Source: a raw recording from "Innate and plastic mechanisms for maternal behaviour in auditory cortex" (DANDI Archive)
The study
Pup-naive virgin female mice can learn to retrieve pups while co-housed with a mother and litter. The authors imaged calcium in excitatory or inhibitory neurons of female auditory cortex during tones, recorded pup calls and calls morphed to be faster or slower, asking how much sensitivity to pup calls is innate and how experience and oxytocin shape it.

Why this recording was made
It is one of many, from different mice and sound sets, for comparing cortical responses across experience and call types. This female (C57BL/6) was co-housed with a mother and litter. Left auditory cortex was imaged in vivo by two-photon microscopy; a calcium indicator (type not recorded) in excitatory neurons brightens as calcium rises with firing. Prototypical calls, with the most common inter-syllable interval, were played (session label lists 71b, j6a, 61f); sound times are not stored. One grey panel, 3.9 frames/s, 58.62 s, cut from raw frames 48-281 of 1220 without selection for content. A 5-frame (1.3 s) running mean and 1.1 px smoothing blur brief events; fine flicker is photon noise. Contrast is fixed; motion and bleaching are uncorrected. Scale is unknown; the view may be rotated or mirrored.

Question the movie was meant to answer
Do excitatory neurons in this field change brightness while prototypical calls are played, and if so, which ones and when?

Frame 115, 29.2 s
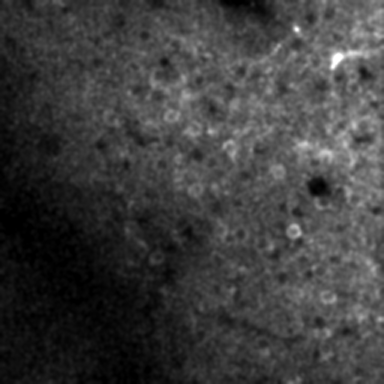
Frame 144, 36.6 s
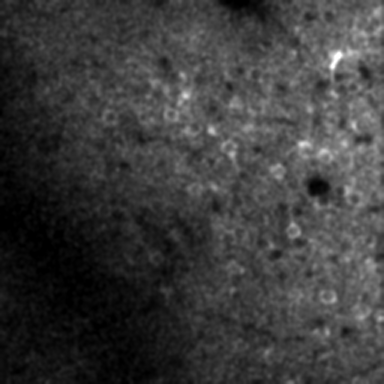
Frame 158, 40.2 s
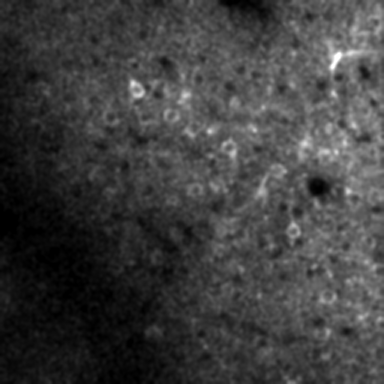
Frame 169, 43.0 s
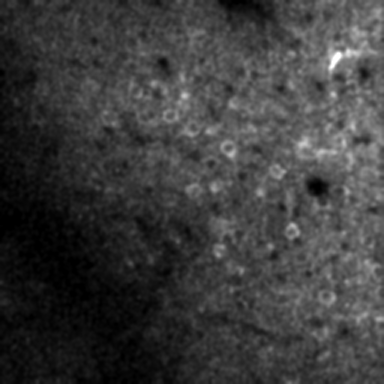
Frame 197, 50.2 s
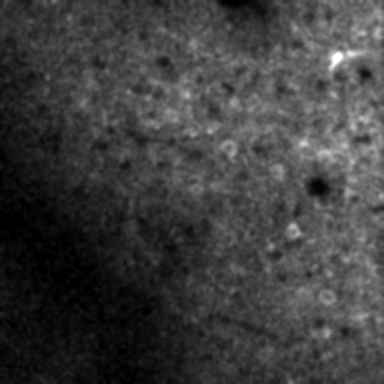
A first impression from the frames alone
A sparse group of excitatory neurons brightens together once in 58.6 s. Seen: from about 39 s several scattered somata and processes that are dim or invisible at rest brighten and then fade by about 43.5 s, while established rings, dark nuclei and the vessel-like hole largely keep their outlines. Per the notes, the upper-left neuron nearly triples and the field rises about 8%. Established: firing fills soma and dendrites with calcium-dependent signal that decays over about a second. Inference: this is a real population event. It could be a call response, arousal or movement-related activity, or spontaneous. Its single occurrence is unexplained if calls were repeated during the clip.

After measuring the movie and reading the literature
Scattered auditory neurons light up together once
In one mouse's auditory cortex, 24 scattered bright spots, probably cells and processes, lit up together for about two seconds while neighbours stayed in focus; whether a sound or the brain's own activity caused it cannot be told.

Not testable here: sound times, movement, a depth stack and the full recording are missing. The cause of the event is therefore open; what follows separates what is seen from what is inferred.

Seen. At about 40 s, 24 of 39 sites with any transient in the later 36 s of the clip reach their peak within the same 13 frames (about 3.3 s). Random timing gives about 8, never more than 15. Some weak sites may be noise or parts of one cell, so this is not a firm cell count. Ten stronger sites rise to half-height within one second and fade over about one to three. The upper-left neuron gains 2.6 times its resting signal. Masked of bright spots, the field still rises 7.9%.

Focus. Real depth shifts at 11 and 18-20 s serve as a positive control. In the event, 79 of 87 resting structures change by less than a tenth; in the later depth shift, 49 of 87 do. Contrast of resting structure stays at 0.99 against 0.75-0.80. The dim lower-left corner cannot be judged. The running mean can blur onset order but cannot join distant sites.

Recurrence. The same set does not recur in two further clips of this field. Its upper-left neuron does in both, and three other sites brighten at other times in this clip. One of the two clips holds two possible bursts of mostly other sites, in focus. So the event is unique in its membership, perhaps not in kind.

Cause, inferred. The field mean of rec_15980532 repeats every 40 raw frames, 10.24 s, and this phase predicts 2 of 4 independent movies, from two other mice, one of them pup-naive. It may be the playback rhythm. In the main clip, field rises at 29.5 and 49.7 s fit it; the event comes 1.0-1.3 s late and worsens the fit (r 0.15 with it, 0.44 without; neither significant). A slow ramp and an image shift 2-3 s earlier also point away from a simple response. I put a spontaneous or arousal-linked burst at about 50% and a variable call response at about 45%: effectively undecided.

Known. Irregular sparse ensembles in mouse auditory cortex, with and without sound, are published (PMC6737089), as are different ensembles on repeats of a sound (PMC12685297). The source paper could not be opened. The first reader's event is real and its caution about cause was right; nothing new is established. A by-product worth checking with the authors is the possible trial clock.

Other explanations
Variable response to a call, about 45%. For: the clock, and field rises at 29.5 and 49.7 s at phases 6 and 5. Against: the main clip's own clock fit is not significant (surrogate p 0.05; independent template, circular shift p 0.33, or 0.08 without the event); the event is late; being within about 6 frames of a clock peak has a chance of roughly one in three (my arithmetic); the other two still clock trials show no such burst.
Depth shift or tilted plane, about 3%: against; for, the dim lower-left corner cannot be judged and there is no stack.
Noise, smoothing, display or splice artefact, below 1%. The 5-frame running mean and 1.1 px blur could stretch and time-blur events, making onsets within 1.3 s look closer, and can hide a firing order; they act per pixel or locally, so they cannot make distant sites brighten together. No projection was used. The 230-frame excerpt does make it look unique.
Neuropil spill-over alone, below 2%: local-background-subtracted rises to 2.6. Pathological burst, below 1% (inference).

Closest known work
Nearest: PMC6737089 (opened by passages). Pyramidal cells in awake mouse A1 form ensembles very variable in size, with quiet and active periods, with and without tones. Same: irregular sparse co-activation. Differs: tones, no pup calls or co-housing. Left as new: nothing established; only one instance in a co-housed female.
PMC12685297 (opened by passages): repeats of one sound activate different sparse ensembles. Differs: tones, holographic stimulation.
PMC6968873 (opened by passages): spontaneous correlated activity of auditory cortex cells over weeks with a small stable core. Differs: network statistics, no sounds.
PMC5830453 (opened by passages): Fos-tagged cells responding to pup calls in mothers; electrophysiology.
PMC8387235 (opened), PMC13321355 (opened): maternal experience and pup-call responses; the passages read do not show this event.
PMC2214813, PMC10749876, PMC10499203: abstracts only.

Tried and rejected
Focus change: rejected. Every site active only once: rejected. Same ensemble recurring: not found in 2 clips, while the method finds the event itself at about 0.97. My first draft overlooked the 12-14 blob windows in rec_15980532; checked now and in focus. Clock locking of this event: not supported. Clock in rec_15980536 and rec_15980514: not found (p 0.20, 0.31). Period specificity: with templates from rec_15980532, period 40 is best for rec_15980735 (0.60, next 0.35 at period 35) but only second for rec_15980585 (0.33, against 0.35 at 41). Field peaks at 10-20 s are mixed with depth shift and not used. Smoothed neuropil component: confounded by focus and the event, not relied on.

